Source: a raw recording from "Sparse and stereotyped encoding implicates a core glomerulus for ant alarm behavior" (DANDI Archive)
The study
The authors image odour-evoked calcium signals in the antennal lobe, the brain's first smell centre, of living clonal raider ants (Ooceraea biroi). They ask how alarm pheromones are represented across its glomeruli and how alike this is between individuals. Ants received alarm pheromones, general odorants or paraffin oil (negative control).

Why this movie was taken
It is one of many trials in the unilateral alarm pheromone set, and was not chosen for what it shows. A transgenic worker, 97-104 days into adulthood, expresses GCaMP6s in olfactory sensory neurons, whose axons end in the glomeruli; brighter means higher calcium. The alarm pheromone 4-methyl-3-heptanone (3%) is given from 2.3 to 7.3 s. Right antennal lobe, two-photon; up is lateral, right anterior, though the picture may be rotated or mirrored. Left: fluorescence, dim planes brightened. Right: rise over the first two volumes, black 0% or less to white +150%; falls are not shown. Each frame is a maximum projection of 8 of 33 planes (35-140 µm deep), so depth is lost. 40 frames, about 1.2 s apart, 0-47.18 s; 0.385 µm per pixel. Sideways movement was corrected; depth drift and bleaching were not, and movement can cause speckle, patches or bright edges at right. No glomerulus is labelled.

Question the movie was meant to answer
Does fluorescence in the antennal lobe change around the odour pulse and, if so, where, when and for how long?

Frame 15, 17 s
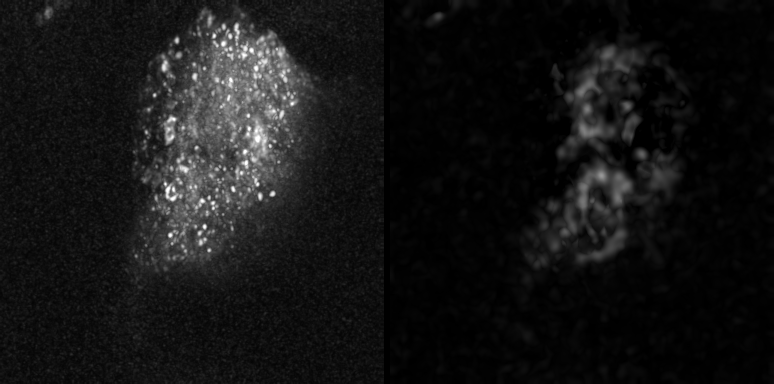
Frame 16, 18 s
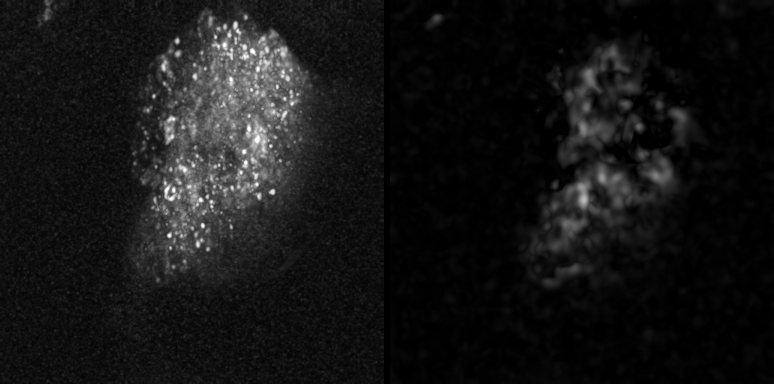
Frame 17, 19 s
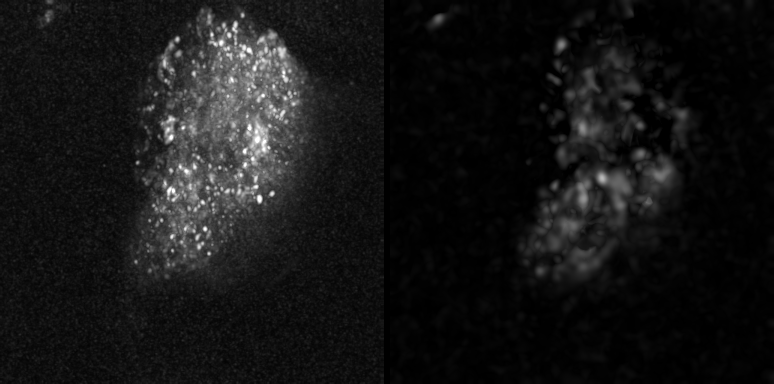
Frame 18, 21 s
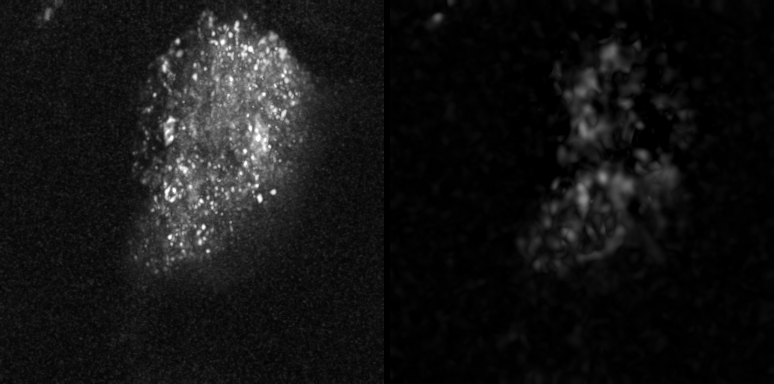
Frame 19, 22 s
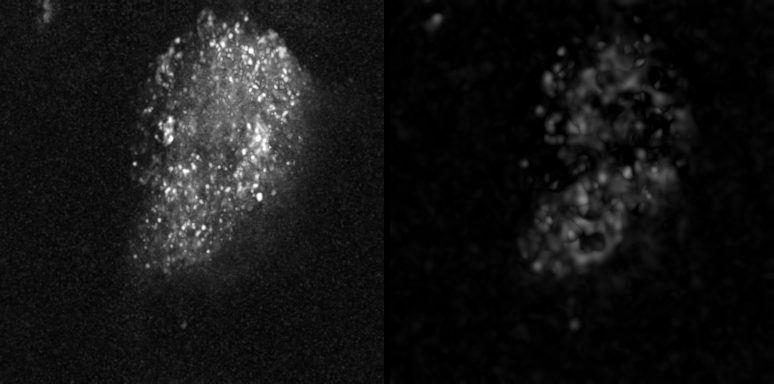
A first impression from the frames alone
A broad rise in sensory terminals starts almost 10 s after the odour ends and takes many seconds to fade. Seen: the rise map is almost empty at 13-15 s, fills much of the posterior and medial lobe by 17 s, is strong through 19-21 s and is small by 33 s. My earlier notes put the raw gain at about 12% within two volumes. The haze brightens more than the grains, and several contours keep their places while the grains rearrange. Known: the signal is in receptor-neuron axons, so a broad rise means many axons firing, or their terminals being modulated, without the pheromone on. Inference: spontaneous synchronised firing, release from presynaptic inhibition, antennal or head movement drawing in air, or an unrecorded odour. It is the largest event in the trial and its timing does not fit a direct response.

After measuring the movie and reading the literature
Late, broad brightening in ant smell-nerve endings
In one trial of one ant (1 of 6 movies), the back and inner parts of the first smell centre brightened together about 9 seconds after a weak alarm scent had ended and then dimmed over 10 seconds or more; this is probably nerve-ending activity, but movement is not excluded and the trigger is unknown.

Missing first: this movie cannot prove a calcium event. That needs single-plane traces after 3D registration and a calcium-insensitive channel. A maximum projection of 8 of 33 planes, with dim planes amplified, could turn a small depth shift into a brightness change, although the same processing produced no comparable step without a gross movement in the 5 other movies.

What is seen, in 1 of 6 movies, is clear. The odour produced little. Then, 8-10 s after it ended, the diffuse glow of sensory-axon terminals rose 19.5% in two volumes, ten times the usual scatter; five other haze measures give 14-19%. The first reader's 12% for the whole lobe is right (+11%). Posterior and medial regions rose most, up to 27-29%, anterior and lateral ones about 7%. Bright grains stayed level, however chosen. Mean brightness fell to half by about 25 s.

Several points favour calcium. A laser step would lift the grains. The pattern was absent before onset, so tissue did not simply return to an earlier depth. At frames 15-16 the grain texture is as close to the earlier image as at ordinary times, and the glow does not follow texture later, though with 18 volumes that test is weak. In a gross movement, in rec_16002462, everything dims together.

Several points count against it. Texture changes at onset (0.54 and 0.52 with the previous volume) and again at frame 17 (0.49 with the earlier image). About half of the spatial pattern remains to the last frame: a lasting shift would do that, as would uneven bleaching, which drifts the same ratio in this ant's other trials, or calcium that stays high. Light outside the lobe also rises, but less with distance, as scattered glow would. I put real calcium at 0.65 and movement at 0.28.

The trigger is untested. Direct odour drive is unlikely: the map differs from odour time (r=-0.14), and neither the 3% repeat nor the 48% trial of this ant shows a step in the aligned region. Spontaneous synchrony, stray air, altered presynaptic control and failing health all remain.

The source paper could not be read. The nearest known result opened is an abstract on synchronous, sawtooth-shaped events in late pupae of this species. A late, regional event in an old adult is what would be new; I did not find it in print. Drosophila receptor axons have OFF signals, but these evolve at offset. With one event, this is a lead: the full stack and all trials of this ant, paraffin oil included, would settle it.

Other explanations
1. Tissue or depth movement (about 0.28). For: texture changes at f14-15, low texture and local shifts at f17, partial persistence of the pattern (a lasting shift would leave a residue), brightness falling beforehand. Against: event pattern absent before onset (amplitude -0.19 to 0.15 in f1-14), so not a simple snap-back; grains level; sideways shifts mostly within about 1 px at f14-16; a clear movement in rec_16002462 drops haze, mean and texture (to 0.14-0.24) together, though that was a gross shift and a small depth shift could look different. 
2. Laser or detector gain step (<0.03). For: light outside the lobe rises at the same time. Against: grains level, rise regional, and the outside rise falls off with distance (about 6-8% at 8-20 px, 5-7% at 20-45 px, 4-5% at 45-90 px, 2% beyond), as glow from the lobe would. 
3. Late or OFF odour response (about 0.1 as trigger). Against: starts 8-10 s after odour end, map unlike odour time (r=-0.14), absent in 2 of 2 other trials of this ant. 
4. Spontaneous synchronous firing, air or antennal stimulus, change in presynaptic inhibition, spreading-depolarisation-like or preparation-health event: untested and not separable here. Antennae are restrained in the follow-up's methods, which makes large sweeps less likely. 
5. pH, blood or oxygen effects on fluorescence: untested.

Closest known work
Nearest: PMC13733831 (opened; only the abstract is available): spontaneous calcium events in clonal raider ant sensory neurons, becoming rhythmic, sawtooth-shaped and synchronous in both antennae near eclosion. Same species and indicator in the same neurons; differs in being pupal and rhythmic. What is left as new: one broad, regional, late event in a 97-104-day adult's lobe, if it is calcium. 
PMC5960692 (opened in passages): Drosophila receptor axons have prolonged and OFF calcium signals, odour-specific, with the post-odour pattern evolving at odour offset; this one begins 8-10 s later and did not repeat. 
PMC11265976 (opened in passages): adult ants, same preparation, sparse alarm responses; no broad late event in the text read. 
PMC8691435 (not opened, abstract): clean-air pulses activate honeybee glomeruli; a lead for an air trigger. 
PMC10299490 (not opened, abstract): links between honeybee glomeruli without odour.

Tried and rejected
Laser or gain step: rejected by level grains, regional rise and graded outside glow. Simple snap-back from slow depth drift: pattern absent before onset. Misstated odour time, suggested by the follow-up's frame 9-14 window: focal responses at f4-5 in other trials. Choice of haze filter and of grains: result unchanged. Time constant: unconstrained, not used. Direction of spread: one anterior-medial tile rises 31% at f14, but grains move there, other tiles are mixed in sign and planes are scanned in sequence, so no wave is claimed. Rise panel alone: rejected as a measure because it jumps with movement in other movies. Full return to baseline: rejected for the spatial pattern.

